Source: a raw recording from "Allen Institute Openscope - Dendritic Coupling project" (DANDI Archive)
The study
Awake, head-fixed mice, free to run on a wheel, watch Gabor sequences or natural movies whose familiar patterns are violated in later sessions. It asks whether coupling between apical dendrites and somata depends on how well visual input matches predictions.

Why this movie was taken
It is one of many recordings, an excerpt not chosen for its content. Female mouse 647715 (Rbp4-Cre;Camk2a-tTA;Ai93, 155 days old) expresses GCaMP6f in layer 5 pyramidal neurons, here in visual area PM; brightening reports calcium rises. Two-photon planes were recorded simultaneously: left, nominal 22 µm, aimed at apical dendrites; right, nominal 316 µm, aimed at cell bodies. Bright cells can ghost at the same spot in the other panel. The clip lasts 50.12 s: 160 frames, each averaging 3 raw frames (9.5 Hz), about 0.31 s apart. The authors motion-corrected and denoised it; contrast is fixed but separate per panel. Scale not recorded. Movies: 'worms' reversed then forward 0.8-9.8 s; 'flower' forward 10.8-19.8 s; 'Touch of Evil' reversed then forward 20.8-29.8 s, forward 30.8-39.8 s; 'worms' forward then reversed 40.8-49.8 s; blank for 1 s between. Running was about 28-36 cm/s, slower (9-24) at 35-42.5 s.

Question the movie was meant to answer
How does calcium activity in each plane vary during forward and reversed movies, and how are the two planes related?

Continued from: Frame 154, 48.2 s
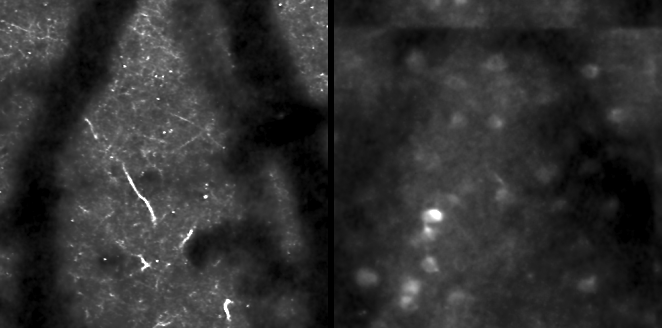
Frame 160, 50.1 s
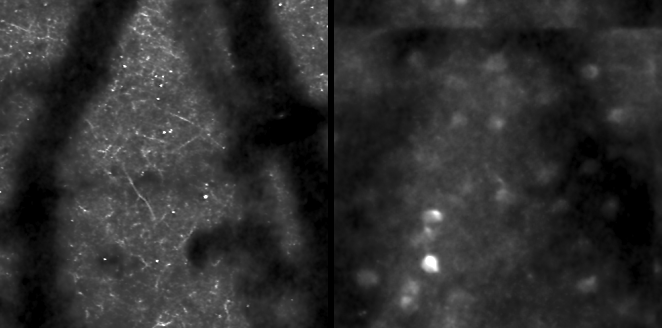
The apical tuft event ends as a unit, and a layer 5 neuron then fires as 'worms' gives way to the blank at 49.8 s. The flaring branches stay intense through 48.9 s and dim together by 49.2 s. This shared rise, plateau and fall makes one tuft with an out-of-view soma more likely, held up by repeated backpropagated bursts or dendritic spikes, though common input to several cells still fits. An oblique segment and one at the apex flash only at 48.9 s, so they probably belong to a separate event.

The top soma keeps fading. The lowest bright-column cell is nearly flat through 49.8 s, then saturates at 50.1 s, a strong burst with no comparable tuft flare. It has now risen sharply within about 0.3 s of four of five endings. The two 'worms' clips ended in opposite directions, so one shared final image is an unlikely cause; offset or timing fits better. Its several bouts away from endings, including one after each 'Touch of Evil' onset, rule out exclusive tuning, and a cell this active will meet some endings by chance.

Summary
Layer 5 neurons receive local and feedforward input near their somata and, from other work, long-range feedback on their layer 1 tufts; backpropagating and dendritic spikes can link the two. Here, small, changing sets of neurons fired in separate episodes while the mouse ran. The lowest bright-column cell fired around the ends of 'worms' (10.1 s), 'flower' (19.9–20.2 s), the first 'Touch of Evil' clip (29.9 s) and the last 'worms' clip (50.1 s), but not at 39.8 s. It also fired after both 'Touch of Evil' onsets (21.8 and 31.5 s) and mid-movie (24.3 and 35.9 s). Other somata burst at 13.6, 14.2, 18.3 and 27.1 s, and the top soma rose strongly at 44.8–46.3 s. In the tufts, separated pieces often flared together, mostly for under a second. Such flares followed three of five onsets (11.3, 21.4–21.8 and 41.6 s) and also came mid-movie (14.2, 27.1–27.4 and 48.2–48.9 s).

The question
Partly. Activity clearly varies in both planes, sparsely and cell by cell, but no forward-reversed difference can be claimed: directions were unbalanced, presentations few, switch times unstated and running changed from 35 s. Forward and reversed clips both contained somatic bursts and tuft flares. The planes are related through particular cells rather than as wholes. Four tuft pieces flared together three times (11.3, 14.2 and 20.2 s), each time with the soma beside the dark region. A piece across the left vessel flared with the small cell beneath the top soma at 27.1, 33.7 and 46.3 s. These are probably single neurons seen at both depths. Elsewhere somata fired without a visible tuft event, and the 48.2 s tuft event had no soma in view, as expected if many partners lie outside the two planes. Crosstalk does not explain the pairings: ghosts here are faint blurred discs at a fixed displacement from their soma, not sharp branches. Without tracing, identity is unproven, and 0.3 s frames cannot show which compartment led.

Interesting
First, one soma and the same four branches fired together three times, across a movie onset, mid-movie and a blank. Coupling that ignores the stimulus fits V1, where tuft and soma events were strongly coupled with or without visual stimulation (PMC6974354). Confidence is fairly high for the pairing, low for the direction of flow. Tracing the trunk and imaging faster would settle both.

Second, the lowest bright-column cell fired around four of five endings. In a recording from the next day, with the mouse mostly still, what looks like the same cell rose within about 0.4 s of three of five endings. It may signal offset or expected timing, and running is not required. Confidence is moderate for the pattern but low for the cause, because it fires at other times on both days. Varying clip length unpredictably over many trials would separate these.

Third, separated branches rose, held and dimmed together at 48.2–49.2 s. One tuft with an out-of-view soma, sustained by repeated dendritic or backpropagated spikes, is plausible; my confidence is moderate. Faster volumetric imaging following the trunk, and blocking tuft NMDA receptors, would help decide.

